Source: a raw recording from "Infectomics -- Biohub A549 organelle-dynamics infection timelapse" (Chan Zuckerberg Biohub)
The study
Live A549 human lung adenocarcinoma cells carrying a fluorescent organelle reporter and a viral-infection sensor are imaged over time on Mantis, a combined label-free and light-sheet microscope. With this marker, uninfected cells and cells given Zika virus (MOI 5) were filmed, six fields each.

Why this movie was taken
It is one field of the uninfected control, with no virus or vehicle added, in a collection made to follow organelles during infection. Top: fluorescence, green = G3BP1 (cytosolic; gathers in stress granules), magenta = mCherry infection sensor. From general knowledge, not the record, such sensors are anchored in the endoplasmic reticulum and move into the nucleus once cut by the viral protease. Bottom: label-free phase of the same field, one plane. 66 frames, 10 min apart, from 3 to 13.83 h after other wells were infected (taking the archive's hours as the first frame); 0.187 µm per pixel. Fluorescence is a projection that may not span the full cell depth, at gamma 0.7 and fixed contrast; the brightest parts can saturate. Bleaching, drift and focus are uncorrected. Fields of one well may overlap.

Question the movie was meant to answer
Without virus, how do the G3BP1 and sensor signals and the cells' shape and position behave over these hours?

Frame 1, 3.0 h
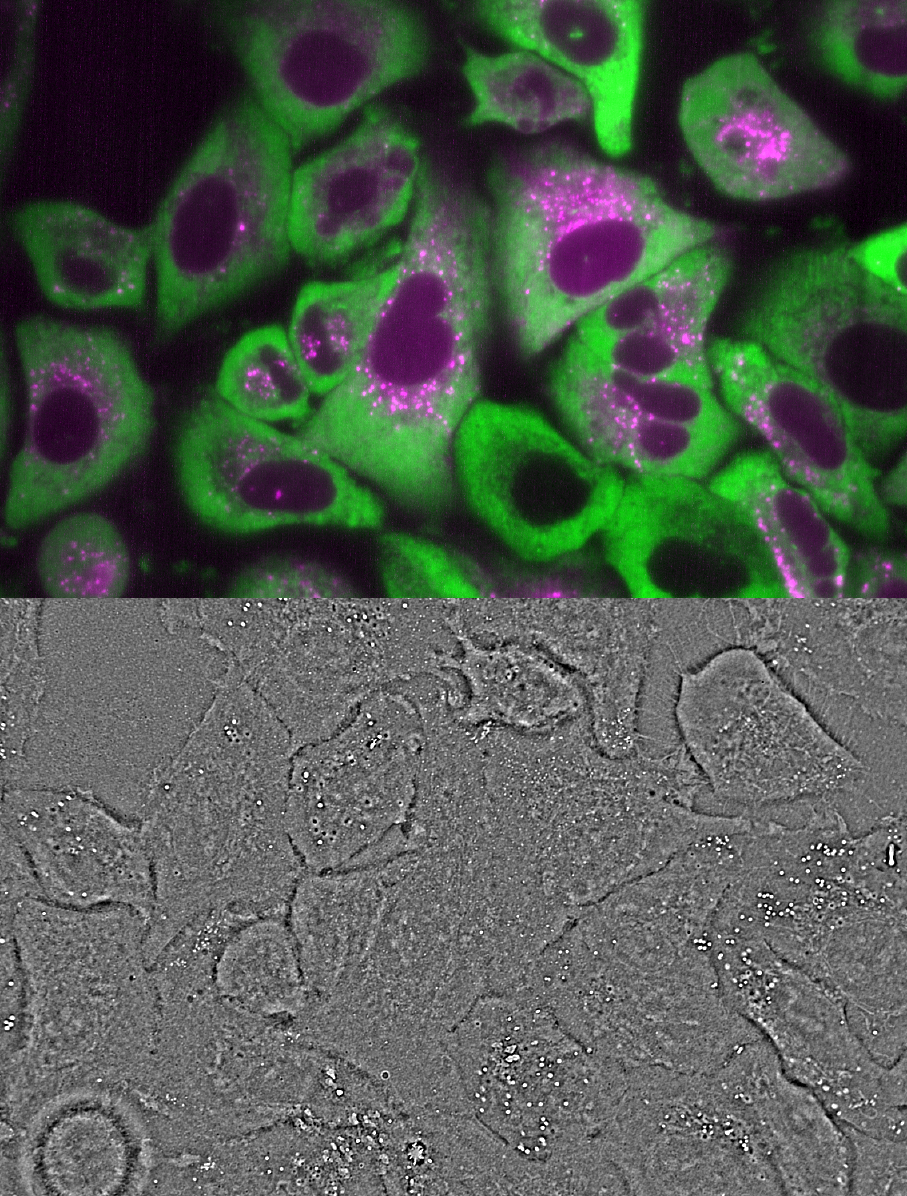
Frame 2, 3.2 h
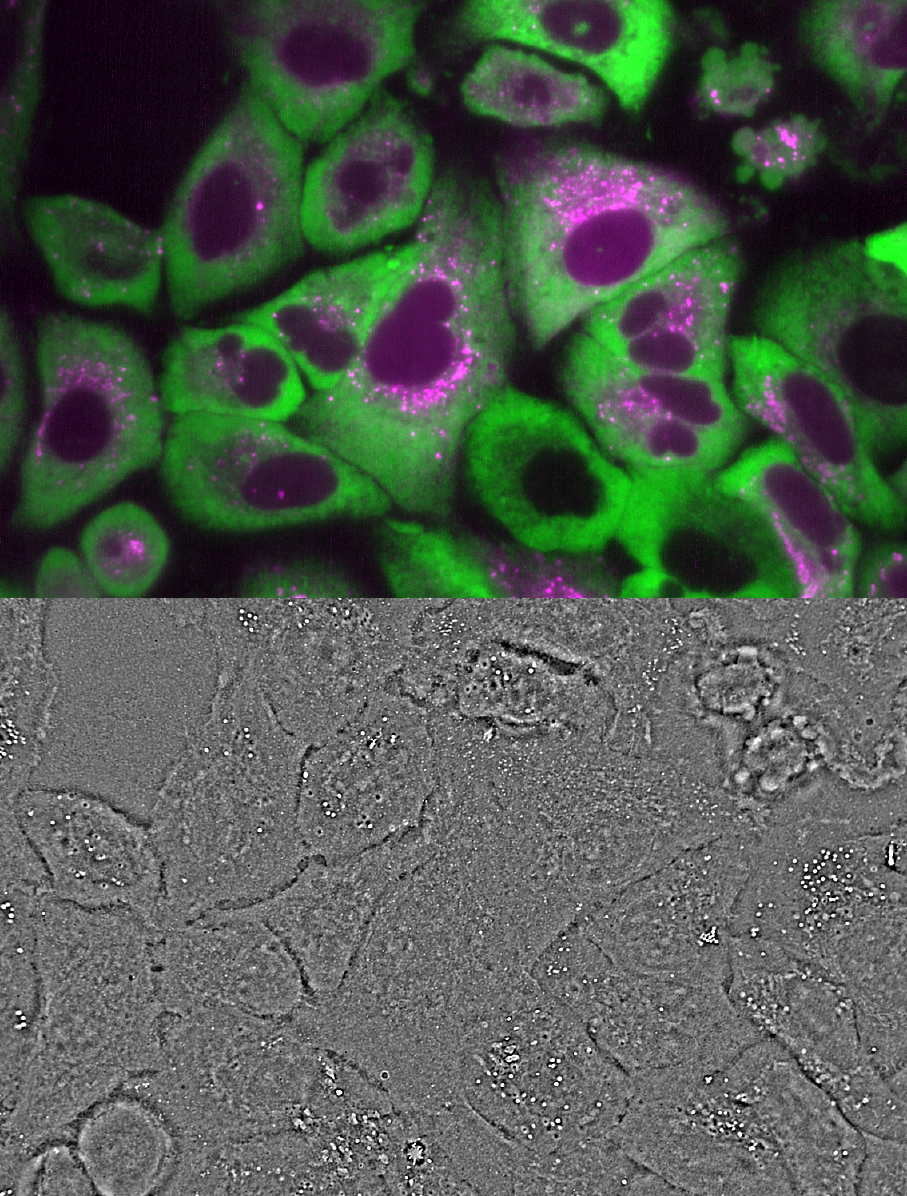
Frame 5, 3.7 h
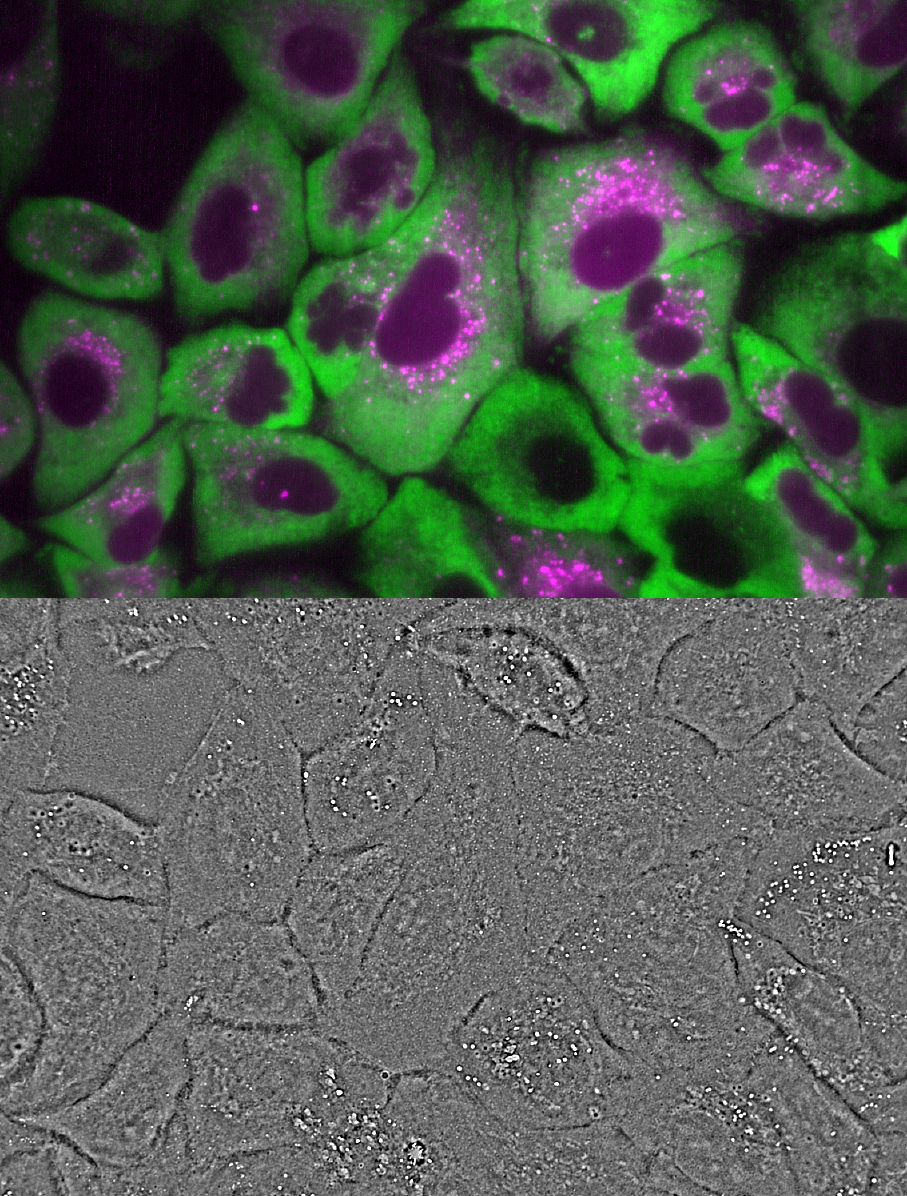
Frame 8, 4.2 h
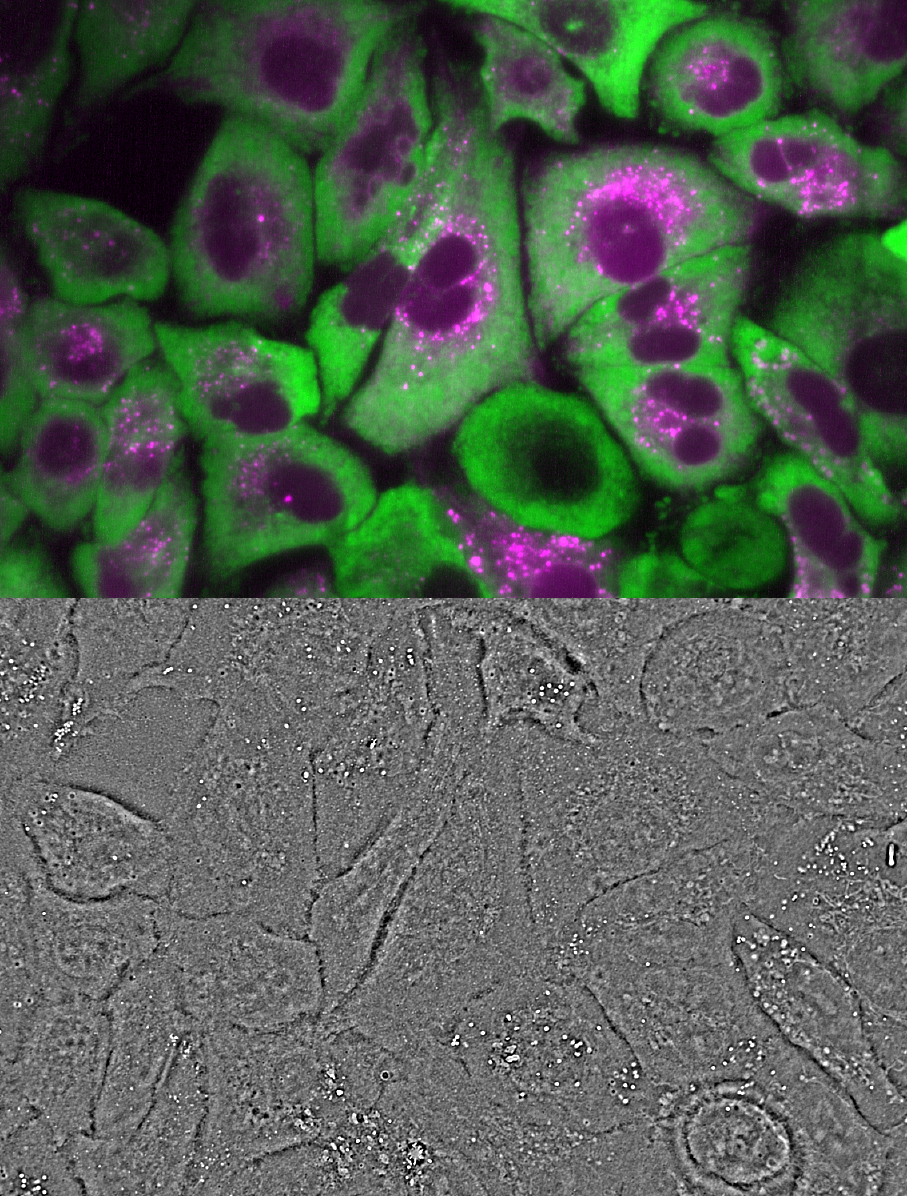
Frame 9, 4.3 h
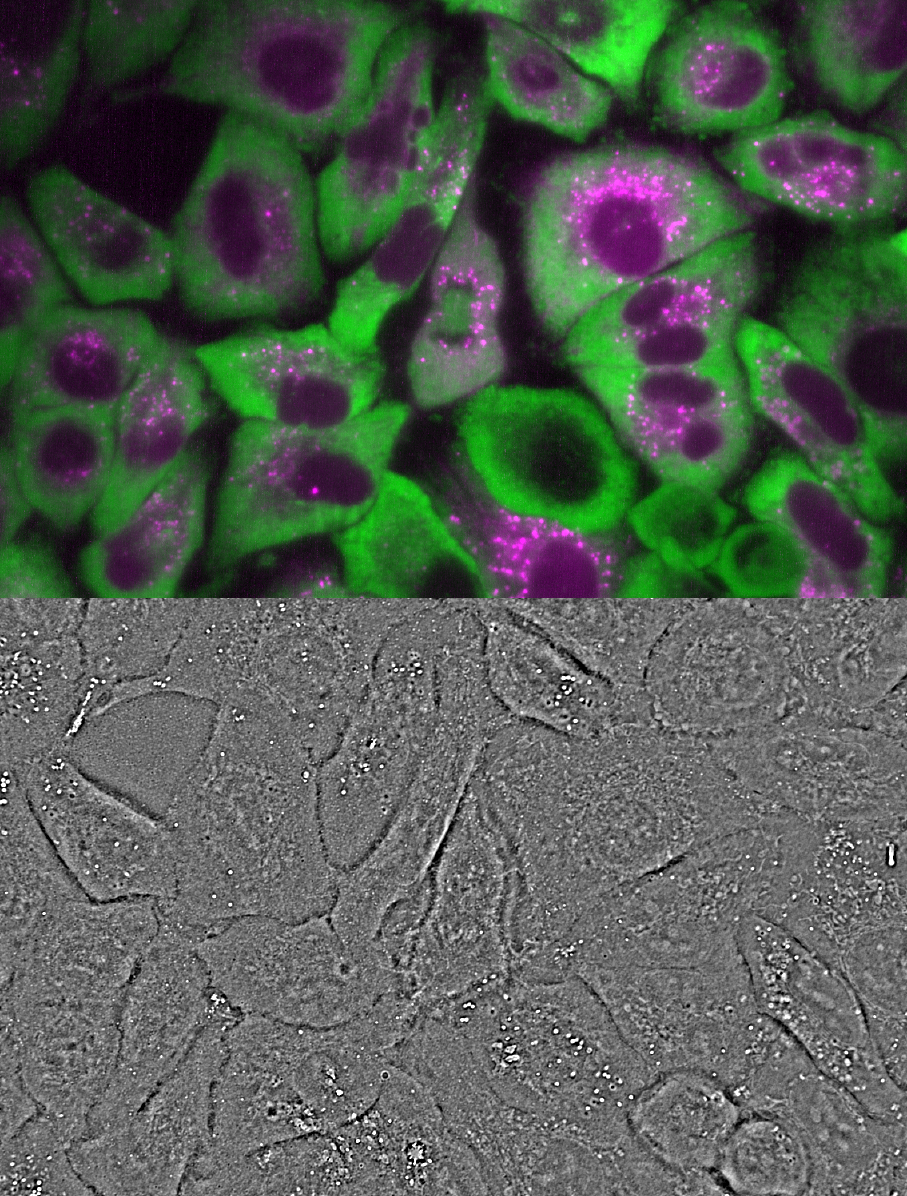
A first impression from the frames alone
One bright sensor focus stays on or inside the same nucleus through interphase. Seen: a single compact sensor spot lies within the outline of this G3BP1-excluding nucleus in most sampled frames from 3.0 h to just before mitosis, while ordinary cytoplasmic puncta in other cells rearrange from frame to frame. Inference: it could be a sensor aggregate inside the nucleus, a lysosome or ER pocket trapped in an envelope invagination, or a vesicle held on the nuclear surface. The first would mean some sensor reaches the nucleus without virus; the others would mean a long-lived envelope structure. The notes do not mention it, and an automated nuclear score could count it as signal.

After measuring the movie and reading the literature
Bright sensor spot travels with one nucleus
In one uninfected cell out of six movies, a single bright dot of the infection sensor moved and turned with the nucleus for about six hours, then faded about half an hour before the cell divided; whether it sat inside the nucleus or on its surface cannot be told from these images.

The test that would place this spot, a z-stack with lysosome and lamina markers, cannot be run on these files. What follows is one cell: 1 of 92 nuclear tracks in six movies, by a conservative detector, from fields that may overlap.

The sensor normally shows as many small puncta around the nucleus, probably lysosomes and ER (general knowledge). In one uninfected cell, one punctum is there in every frame from 3.0 to 9.2 h, weak at 9.3 h and absent at 9.5 h, 30-40 min before the cell is seen dividing. In 14 of frames 12-27 it is among the two brightest puncta in the field.

It is one object tied to the nucleus. The nuclear axis swung through about 80 degrees, yet the focus kept its place in the nuclear frame within about 3 px. Linked with nuclear movement and rotation removed, it makes one 36-frame track; with rotation left in, the longest piece is 13 frames, with nothing removed 5. Other bright puncta last at most 9 frames in any of the three. A looser gate lets others reach 13-14 and a tighter one breaks the focus into three. A faint second focus 5 um away turns with the nucleus in frames 1-25 (r=0.96). A succession of lysosomes and fixed debris are therefore unlikely.

Its depth is unknown, and the projection could place a body above or below the nucleus within the outline. It cannot easily invent the rotation. For 3.3 h the spot lies 1.5-3 um inside the outline at nuclear G3BP1 level, favouring the interior or a pocket. Later it is at the rim with some G3BP1 overlap. It is wider than most puncta, meaning a larger body or slight defocus. I favour an mCherry-rich lysosome or aggregate fixed to the envelope (0.55) over a nucleoplasmic aggregate (0.30).

That sensor reaches the nucleus without virus is possible, not shown. The nucleus did not fill relative to its cytoplasm, unlike nuclei in Zika wells. A score from the nuclear median would hardly notice the spot; one from the maximum would.

The fading is not general defocus: the field stays sharp until frame 41 and neighbouring puncta keep their contrast. But this nucleus blurs as the cell rounds, so dissolution is not shown.

No paper accompanies the record. Static envelope-associated endosomes, mCherry autolysosomes at nuclei and lysosome-stable mCherry are published. New is only the six-hour, rotation-locked case.

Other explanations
(a) Sensor aggregate in the nucleoplasm, 0.30. For: deep in the outline early, G3BP1 at nuclear level, rotation with a second focus, fading before division. Against: late rim position; no nuclear filling with sensor relative to cytoplasm (0.092/0.081 at frame 1, 0.115/0.115 at frame 27), unlike the Zika wells at frames 24-40.
(b) Envelope tunnel seen end-on, 0.07. For: line-like folds in other nuclei. Against: far brighter than visible envelope; a cytosol-filled tunnel should show G3BP1, as in a check.
(c) Succession of lysosomes, 0.02: 36-frame track against at most 8 at the same gate.
(d) Debris, hot pixel or compression, 0.02: it rotates with the nucleus, and is lost by linking without registration.
(e) Autofluorescent or ingested particle on the nucleus, 0.04: no spectral control; no consistent phase-dense body.
LOSS, frames 38-40: field sharpness holds until 41 and puncta within 50 px in the same cell keep their contrast (top-ten mean 0.085, 0.096, 0.087, 0.082 in frames 37-40), so general defocus is not the cause. The nucleus itself blurs in G3BP1, so it may have risen from the slab; dissolution, detachment and depth change remain unseparated.

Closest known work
Nearest opened: PMC4579783 (passages): nuclear envelope-associated endosomes carrying Pseudomonas exotoxin A are largely static and dock on the nucleus. Same: slow vesicle at the nucleus. Differs: several per nucleus, decline within about 3 h, exogenous cargo. Left as new: only that one mCherry-sensor punctum kept station for about 6 h through nuclear rotation and faded before division, in one cell.
PMC13399571 (opened by passages): mCherry in autolysosomes that fuse with the envelope, uninfected HeLa. Same: mCherry at or in nuclei without virus. Differs: free mCherry, no single focus followed for hours in the passages read.
PMC9640912 (opened by passages): ER-anchored flavivirus reporter filmed 20 h; translocation not observed in mock cells. Differs: GFP reporter in U2OS; no persistent focus in the passages read.
PMC3931630 (opened by one passage): mRFP/mCherry fluorescence persists in lysosomes. Explains puncta, not nuclear locking.
PMC2593798 (abstract only): huntingtin aggregates indent the envelope.
PMC7563309 (abstract only): late endosomes in nucleoplasmic reticulum.

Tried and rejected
First nearest-peak tracker jumped off the spot; replaced. First nucleus mask leaked into the juxtanuclear zone; stricter mask used. First cross-movie detector gave no output, reason unknown; rewritten. Looser hit in field_C_1_002000 rejected on viewing. Growth of intensity not pressed: saturation and possible depth change. A width test for depth did not decide. Whole-cell defocus as the cause of the loss was tested and not supported.

